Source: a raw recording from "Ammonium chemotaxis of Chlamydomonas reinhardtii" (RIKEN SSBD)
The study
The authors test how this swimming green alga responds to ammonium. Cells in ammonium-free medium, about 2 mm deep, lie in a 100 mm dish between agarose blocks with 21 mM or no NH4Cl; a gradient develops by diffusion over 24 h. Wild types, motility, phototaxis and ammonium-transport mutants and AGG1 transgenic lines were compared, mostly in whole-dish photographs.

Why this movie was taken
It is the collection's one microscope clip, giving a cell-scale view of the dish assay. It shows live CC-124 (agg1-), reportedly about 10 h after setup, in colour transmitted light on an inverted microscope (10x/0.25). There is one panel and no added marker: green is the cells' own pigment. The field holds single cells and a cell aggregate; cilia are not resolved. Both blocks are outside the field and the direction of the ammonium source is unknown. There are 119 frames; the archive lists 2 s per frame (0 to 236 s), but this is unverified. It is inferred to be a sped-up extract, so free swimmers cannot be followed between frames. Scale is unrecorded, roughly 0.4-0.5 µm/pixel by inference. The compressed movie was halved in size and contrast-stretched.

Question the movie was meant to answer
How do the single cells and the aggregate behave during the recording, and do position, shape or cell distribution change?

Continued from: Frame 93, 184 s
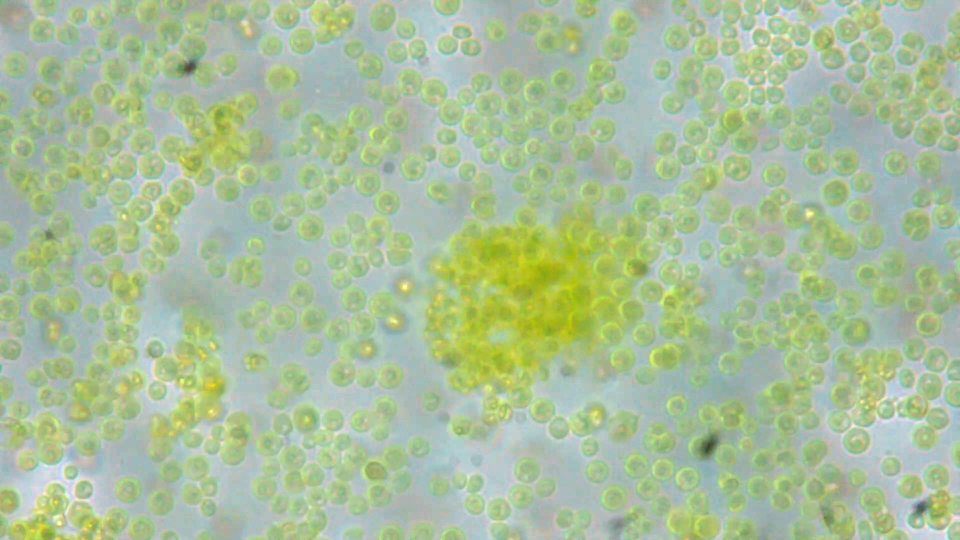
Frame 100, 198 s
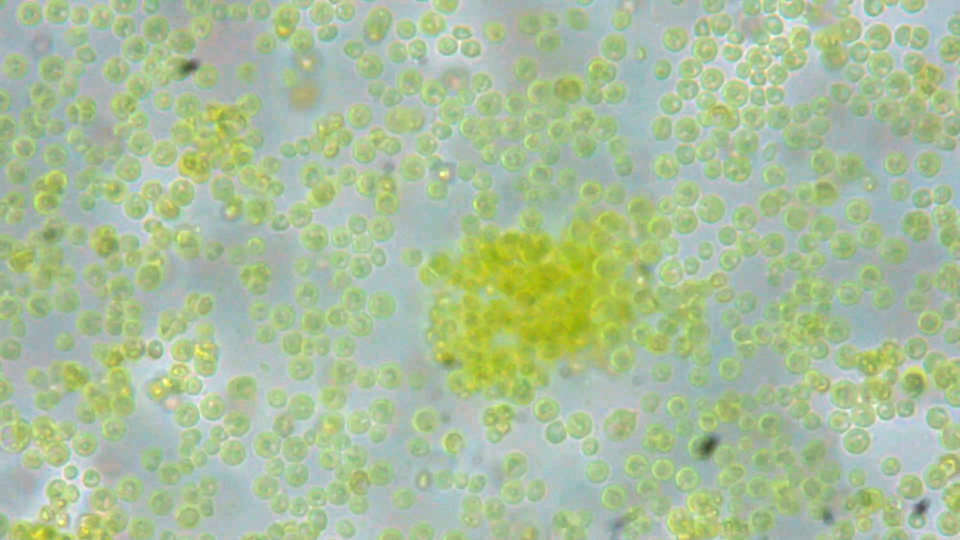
The aggregate rearranges internally and its rightward creep stalls: after edging a little farther by 194 s its centre is back where it was by 198 s, its lower left margin holds, and a few cells project from its upper left side by 192-196 s. The pale gaps inside its lower-left part shrink somewhat by 198 s but do not close. The mass behaves like a loosely packed pile whose cells shift into and out of spaces, probably through members' ciliary activity, although cells could also have joined at its edge. The small clump below stays nearby without fusing, and its four cells keep together; at 192-194 s they lie within one rounded outline, which suggests sister cells still held together rather than strangers in passing.

Near the greyish body, the column of absorbing cells splits by 186 s and disperses by 188 s. Refractive cells keep regrouping in the bright gap, and a looser group gathers to its left by 198 s. A large single that had rested against the greyish body through 192 s is gone by 194 s, so a cell can leave a settled site within about one frame, probably by swimming. The greyish body stays put, as does a lobed, possibly dividing cell nearby, while the bright-centred cells beside the aggregate are gone by 186 s. Exchange among the singles remains local, with no shared direction.

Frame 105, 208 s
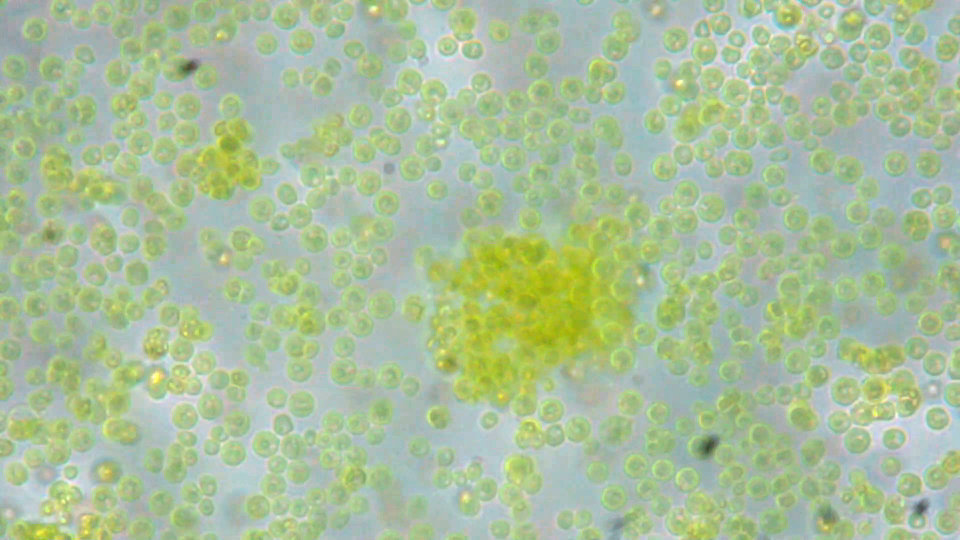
The upper-left clump contracts into a tighter mass: its loosely spaced cells draw together between 202 and 204 s, and the cluster stays compact to 208 s. Motile members probably slid together or others swam in, as this is too quick for growth. The small clump below the aggregate behaves differently: its four cells stay together while it moves about one cell diameter to the right and slightly down, coming to rest against a pair of singles by 208 s. Such cohesion fits sister cells that have not separated, or a firm attachment, better than a chance encounter.

The aggregate settles downward by about a third of a cell diameter, while the pale gaps inside its lower-left part widen briefly around 202 s and then narrow again. The pile is still shifting internally.

To the left, a partitioned doublet is at a new site by 202 s and stays. Daughters without working cilia may have been pushed there by neighbours. A bright-centred doublet by the bright gap lasts from about 200 to 206 s, so not all such cells are passing swimmers; some probably rest above the focal plane. The greyish body is covered by a granular cell at 208 s. No shared direction emerges among the singles.

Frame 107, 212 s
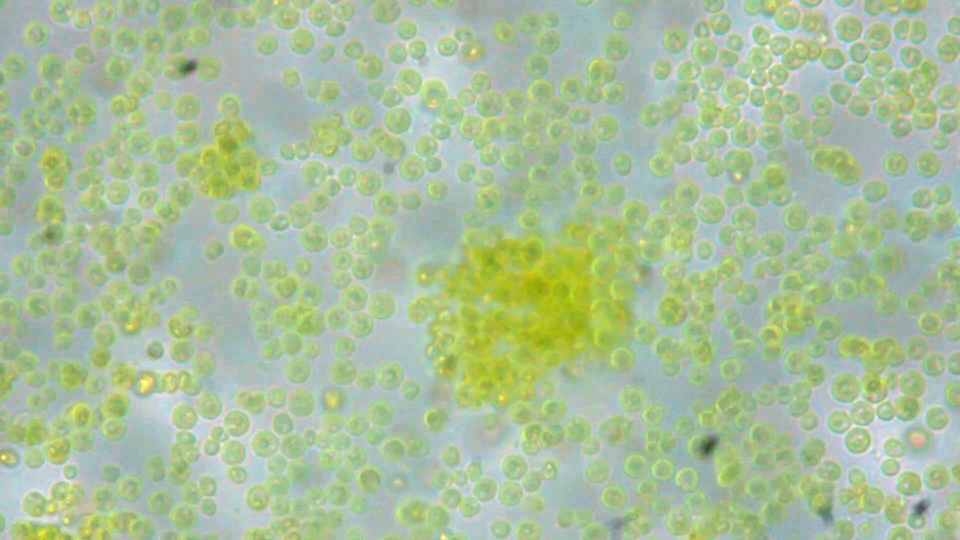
The greyish body beside the bright gap was only covered at 208 s: it is back at its old site by 210 s and stays. The granular cell over it left within one frame, probably by swimming, while the body remained still, as expected of a small resting cell lying on a dark speck fixed to the floor.

Just below it, the loose group beside a bright-centred cell rearranges into a short row by 210 s that holds to 212 s. Resting cells probably shuffled or newcomers settled among them; this is too quick for division.

Elsewhere, loose groups exchange cells while a firmer one holds. The four-celled clump below the aggregate remains together against its neighbouring singles, whereas an absorbing group to the aggregate's upper right clears, and an elongated, strongly absorbing cluster appears farther right by 212 s. The compact upper-left clump persists.

The aggregate keeps its place, size and pale lower-left gaps, with only minor margin changes. No shared direction emerges.

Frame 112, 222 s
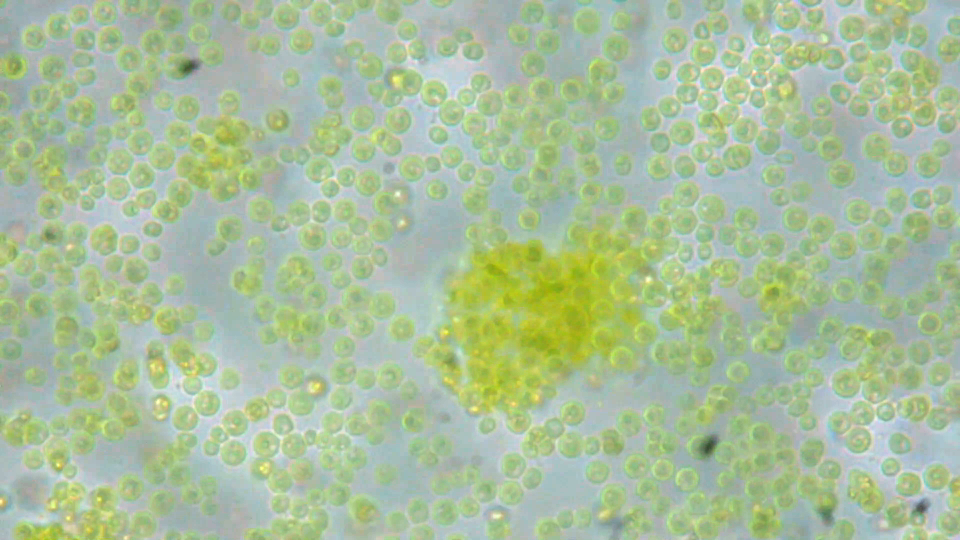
The aggregate creeps right again by roughly half a cell diameter, while floor debris holds still. Its projecting left-hand cells draw in by 216 s and its right edge advances slightly. The pale lower-left gaps widen around 218-220 s and are back to their earlier extent by 222 s, so the mass remains loosely packed as it moves. It is probably driven by its members' cilia, jostling by swimmers or local flow. With the source unknown, even another small rightward shift does not show chemotaxis.

The looser groups come apart. The upper-left clump is compact through 214 s, then loosens from 216 s into paler, separated cells, so its contraction was reversible. The elongated cluster right of the aggregate is gone by 216 s. By contrast, the four-celled clump below the aggregate stays together beside the same singles.

By the bright gap, the short row lasts to 216 s, splits into separate cells and a tight group by 218 s, and rearranges again by 222 s. Its members were resting motile cells, or were displaced by arrivals. The greyish body stays put through 220 s and appears partly covered by an elongated cell or pair at 222 s. The large singles just below hold their places.

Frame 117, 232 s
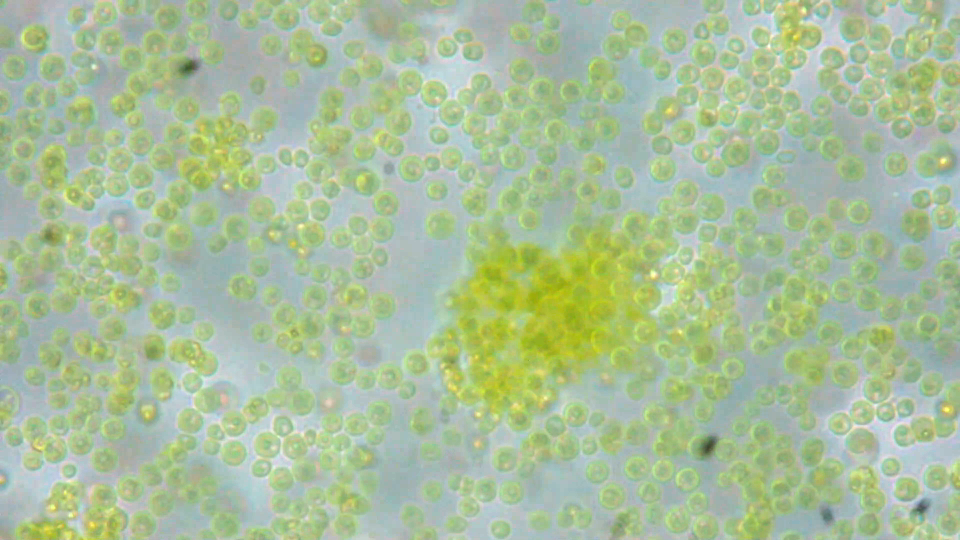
The loose groups left of the aggregate come apart while the aggregate keeps its position and approximate size. Between the upper-left clump and the bright gap, one cluster stretches at 224-226 s, looks denser at 228 s and thins to a short chain by 230 s. Singles and several bright-centred cells lie there by 232 s. A second cluster just below sheds most of its absorbing cells more gradually. Such quick, reversible contacts again suggest motile cells meeting and parting. Large singles around them largely stay, so nothing swept the whole carpet.

At the bright gap, a bright-centred cell or pair holds its site through 230 s and is gone by 232 s, with a similar one about a cell diameter away. It may have shifted, or left as another arrived; either way, it had paused rather than settled for good.

The knot right of the aggregate pales and loosens, whereas absorbing cells farther to the upper right gather into a tight group at 230-232 s. The aggregate's creep has stopped for now, and exchange shows no shared direction.

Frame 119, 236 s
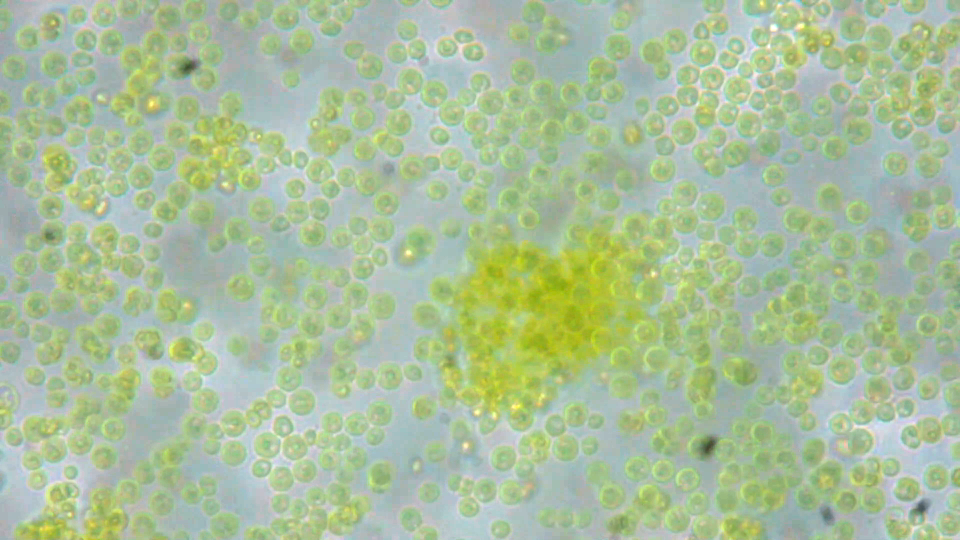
The motile cells keep redistributing to the end, while the aggregate persists in place and at similar size. A few singles stand against its left margin by 236 s, and a bright-centred cell appears nearby. Whether the singles will adhere cannot be known. Beside the bright gap, several cells draw into a compact, strongly absorbing group by 234 s, with fewer distinct outlines by 236 s. A darker neighbour takes on a two-part look within one frame as the cell there shifts off a dark speck fixed to the floor, so this is overlap, not division. A bright-centred cell just below is gone by 234 s, probably having swum away. The tight group at the upper right loosens by 236 s, while large singles near the bright gap stay, as does the four-celled clump below the aggregate.

Over the whole recording, single cells alternate between resting and moving, and many small clumps form and dissolve within seconds, although the four-celled one has held together. The aggregate has moved about three cell diameters from its starting place and become looser without clear recruitment. Weak contacts among motile cells probably explain most of this; with the source direction unknown, the clip cannot demonstrate or exclude chemotaxis.

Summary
*Chlamydomonas* cells here behave as an exchanging population: singles rest near the floor, while motile cells, probably driven by cilia, arrive, pause and leave. Turnover ran throughout and rose: the part of the field changing between frames, leaving out the aggregate, roughly doubled from about 3% to 7.5%. Most small clumps formed and dissolved within seconds to tens of seconds; a knot right of the aggregate gathered by 54-60 s and scattered by 74 s, and the upper-left clump tightened at 202-204 s and loosened from 216 s. This is too quick for growth or division, so weak contacts are the likely cause. One four-celled clump below the aggregate instead held together from about 132 s to the end.

The main aggregate moved in steps. It stayed within about half a cell diameter of its start until 116 s, slid left by about half a cell diameter at 116-122 s, jumped right by more than one at 138-146 s, then crept right and down, ending about three cell diameters away while floor debris stayed fixed. From 138 s it also became lastingly looser, with pale gaps in its lower-left part. Its members' cilia, jostling or local flow could have moved it. Times assume the unverified 2 s interval.

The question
The movie answers this partly. Position changes: singles rest or relocate without an obvious shared direction, while the aggregate ends about 67 pixels right and 35 down (75 in all, roughly 30-38 µm if the inferred scale holds), clearest comparing 0, 122, 146, 184 and 236 s. Shape changes: its outline grows by about 10% while its mean absorption falls by about 8%, mostly from 138 s, with little change in the total pigment signal around it, which fits spreading rather than recruitment. Distribution changes locally as clumps exchange cells (54-90 and 202-232 s). An automated count of cells outside the aggregate rises only from about 470 to 520, with no lasting shift to one side, and part of that could be contrast. Free swimmers cannot be followed between frames. With no known source direction or control, the aggregate's net displacement neither demonstrates nor excludes ammonium chemotaxis.

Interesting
1. The aggregate moves mostly one way after 138 s, after a small step the opposite way, while nearby debris stays fixed. It might be a collectively propelled mass, or one pushed by flow or jostling. The displacement is well supported; its cause is unknown. Track aggregates and passive beads with the gradient reversed or absent, and compare paralysed-cilia mutants.

2. Clumps recur at some sites, notably upper left (0-236 s), despite changing shape and apparent membership. Sticky floor patches, resident cells or local chemical cues could retain visitors. I am moderately sure of the recurrence, not of individual exchange. Image faster with sparse fluorescent cells, and vary the surface coating.

3. Some multi-part cells keep together while neighbours exchange: the four-celled clump below the aggregate travels as a unit (132-236 s), and a doublet moves without separating (132-134 s). *Chlamydomonas* divides by multiple fission into 2^n daughters (PMC10977881), so these may be sisters still joined, adding a differently responding fraction to the assay. Cohesion is well supported; sisterhood is a guess, since stuck cells and overlaps look similar, and one apparent two-part cell was only a cell over a floor speck. Image cilia, walls and nuclei at higher magnification, and compare synchronised cultures.

